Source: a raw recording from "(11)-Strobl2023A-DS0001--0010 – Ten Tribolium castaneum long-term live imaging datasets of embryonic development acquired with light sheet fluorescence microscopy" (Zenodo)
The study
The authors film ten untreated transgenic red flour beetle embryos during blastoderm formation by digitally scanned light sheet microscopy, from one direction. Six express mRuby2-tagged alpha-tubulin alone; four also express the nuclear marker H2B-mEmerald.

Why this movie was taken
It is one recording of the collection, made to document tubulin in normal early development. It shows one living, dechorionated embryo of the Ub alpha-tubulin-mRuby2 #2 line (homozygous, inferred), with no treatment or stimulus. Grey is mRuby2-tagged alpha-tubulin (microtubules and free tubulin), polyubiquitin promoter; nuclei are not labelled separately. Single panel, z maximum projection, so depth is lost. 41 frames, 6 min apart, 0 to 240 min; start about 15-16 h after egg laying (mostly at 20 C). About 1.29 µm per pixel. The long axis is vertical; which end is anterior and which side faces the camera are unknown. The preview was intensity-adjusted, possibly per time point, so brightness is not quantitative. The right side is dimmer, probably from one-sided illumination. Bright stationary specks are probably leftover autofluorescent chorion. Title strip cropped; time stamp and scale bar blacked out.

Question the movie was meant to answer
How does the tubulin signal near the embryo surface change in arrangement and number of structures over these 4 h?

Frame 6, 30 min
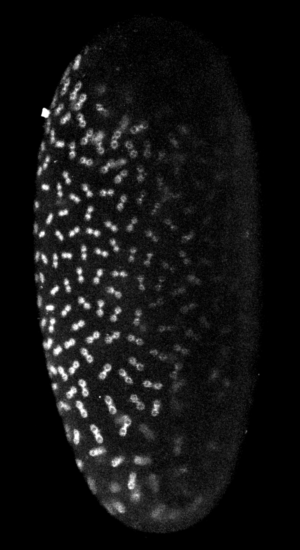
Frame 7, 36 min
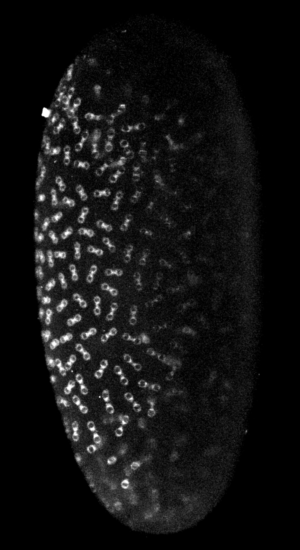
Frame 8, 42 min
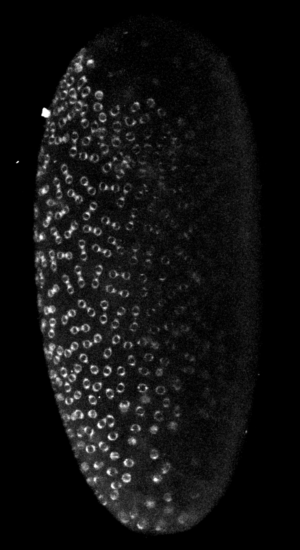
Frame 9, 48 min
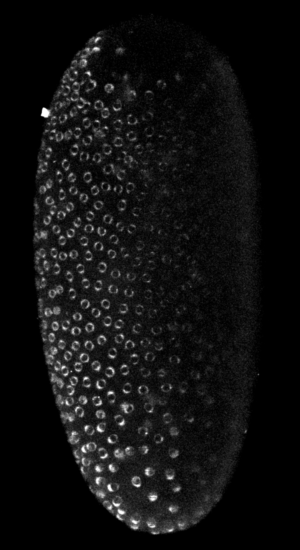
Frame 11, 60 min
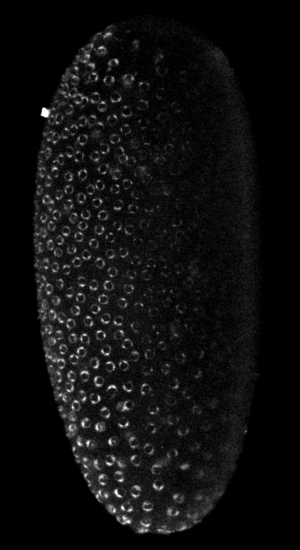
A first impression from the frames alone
Telophase tubulin shifts from around the daughter nuclei to the midzone between sisters. At 30-36 min sisters are two clear tubulin rings joined by a bridge. At 102-108 min rings remain, but the bridge is the brightest part. At 192-210 min mainly a compact, waisted bridge is visible, with little tubulin around the presumed nuclei. The notes stage each form separately but do not treat this as a trend. Inference: central-spindle bundling may strengthen, or centrosomal and perinuclear nucleation weaken, as the embryo approaches cellularisation. Smaller nuclei near the resolution limit and overlap in the projection could contribute.

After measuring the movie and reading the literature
Bridge between dividing beetle nuclei outshines their rings
In three of four beetle embryos, the tubulin bridge between separating nuclei became brighter, relative to the tubulin around the nuclei, from one early division round to the next, but no further rise in the last round could be shown once the smaller size was allowed for.

What could not be tested comes first. Frames are six minutes apart, the films are maximum projections, and no chromatin or midzone marker could be opened. The cause of the change, and exact stage matching, are therefore untested.

Beetle nuclei divide in waves at the embryo surface while cells form. The first reader proposed that late in division tubulin moves, over three rounds, from around the daughter nuclei to the bridge between them. By eye in DS0002 this looks right: rings plus bridge, rings with the bridge brightest, then mostly bridge.

I followed spindles from metaphase and compared midzone with daughter-zone tubulin. A fixed zone exaggerated the trend, because later spindles are smaller. With zones scaled to spindle length, metaphase gives a similar score in every round (1.24-1.57), and the telophase peak in DS0002 runs 1.04, 2.15, 2.23. The rise from round 10 to 11 has an interval above zero in 3 of 4 embryos; DS0004 is +0.20 with an interval crossing zero. No embryo, 0 of 4, shows a resolved rise from round 11 to 12. What survives is one step; the intervals are too wide to prove a plateau.

The peak frame was chosen after seeing the data. One frame after the start, DS0004 goes the other way and DS0002 hardly moves; two frames after, all four embryos rise from round 10 to 11. Round 10 never exceeds a median of 1.17 after metaphase. Slower later mitosis remains the strongest rival.

Could image processing produce it? Linear brightness scaling cancels within a frame. Round 10 pairs shrunk and blurred to later sizes stay at or below 1.17, so in-plane size does not explain the step. Projection through depth, tilt and unknown gamma are not excluded. Slight saturation occurs in DS0002 around round 10. Start frames and regions were chosen by hand. One round 12 scale, in DS0001, was assumed.

Which side changes differs among embryos. Relative to metaphase, daughter-zone tubulin falls from round 10 to 11 in 3 of 4 and rises in DS0001; midzone tubulin rises in 2 of 4 and is flat in the others. Neither stronger bundling nor weaker perinuclear nucleation is established. Bridges last longer in round 12 than in round 10 in 3 of 4 embryos, which fits slower disassembly or simply slower mitosis.

In the passages read, the source paper uses tubulin to stage mitosis and makes no such comparison. The nearest opened work covers one fly cycle or spindle scaling in general. What is left as new is a modest, embryo-variable step between rounds 10 and 11.

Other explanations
1) Stage sampling (about 30%). Longer later mitoses may offer more early-telophase frames, and R is taken at its best frame. For: peak frame differs among embryos (t1-t3), and the midzone lasts longer in round 12 than 10 in 3 of 4 embryos (last frame above 35% of metaphase: DS0002 3,3,4; DS0001 2,3,4; DS0003 2,2,4; DS0004 2,2,2). Against: median R in round 10 never exceeds 1.17 after metaphase in any embryo, and complete rings coexist with the bright bridge in round 11.
2) Projection, resolution and crowding (about 10% for the round 10-11 step; likely the main cause of the extra round 12 effect). Maximum projection favours a compact bundle over a thin shell. The shrink control tests in-plane size and blur only, not tilt, depth or axial blur. Round 12 rings are barely resolved.
3) Label fading or less free tubulin (about 10%). Interphase rings dim too, and the paper says mRuby fades in a related line. Uniform fading cannot change a ratio; a shrinking soluble pool could.
4) Display non-linearity or saturation (under 5%). DS0002 frames 5 and 6 have 287 and 175 pixels at 250 or above, speck included, which could hold round 10 near 1; DS0001 frame 7 has 3 and gives 1.17. Gamma is unknown.

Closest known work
Nearest opened: PMC3080273 (passages), Drosophila cycle 12 embryo versus S2 anaphase B, with plus ends concentrating at the midzone; same structure, but one cycle and no comparison among rounds. PMC10602009 (passages), source of the films, tubulin used to stage mitosis. PMC8774166 (passages), review: spindles and microtubule numbers scale with cell size in early embryos; says whether motor-dependent midzone elongation scaling exists in embryos remains to be explored. Not opened, abstract only: PMC544570 (midzone severing in NRK cells), PMC9259616 (cricket nuclear cycles, no microtubules). PMC12505272 opened by keyword, no match. Left as new: the round 10 to 11 rise in midzone to daughter tubulin in Tribolium.

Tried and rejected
Tracking from every mitotic detection: contaminated by daughters and midzones. Fixed start frames without drift correction: DS0002 mistracked, fixed in a check. Fixed daughter zone: biased by spindle size (metaphase R 1.4 to 3.6), replaced by a scaled zone. DS0001 round 12 scale spoiled by crowding, so 0.64 was assumed; with the failed automatic value R was about 2.2, so this cell depends on the scale chosen. DS0004 round 12 has 19 pairs from one end. Same-frame metaphase references in DS0002 came from a differently lit region and were not used. 'Steady trend over three rounds' and 'loss of daughter tubulin in all embryos' were rejected. Nine literature searches in all, open papers only.

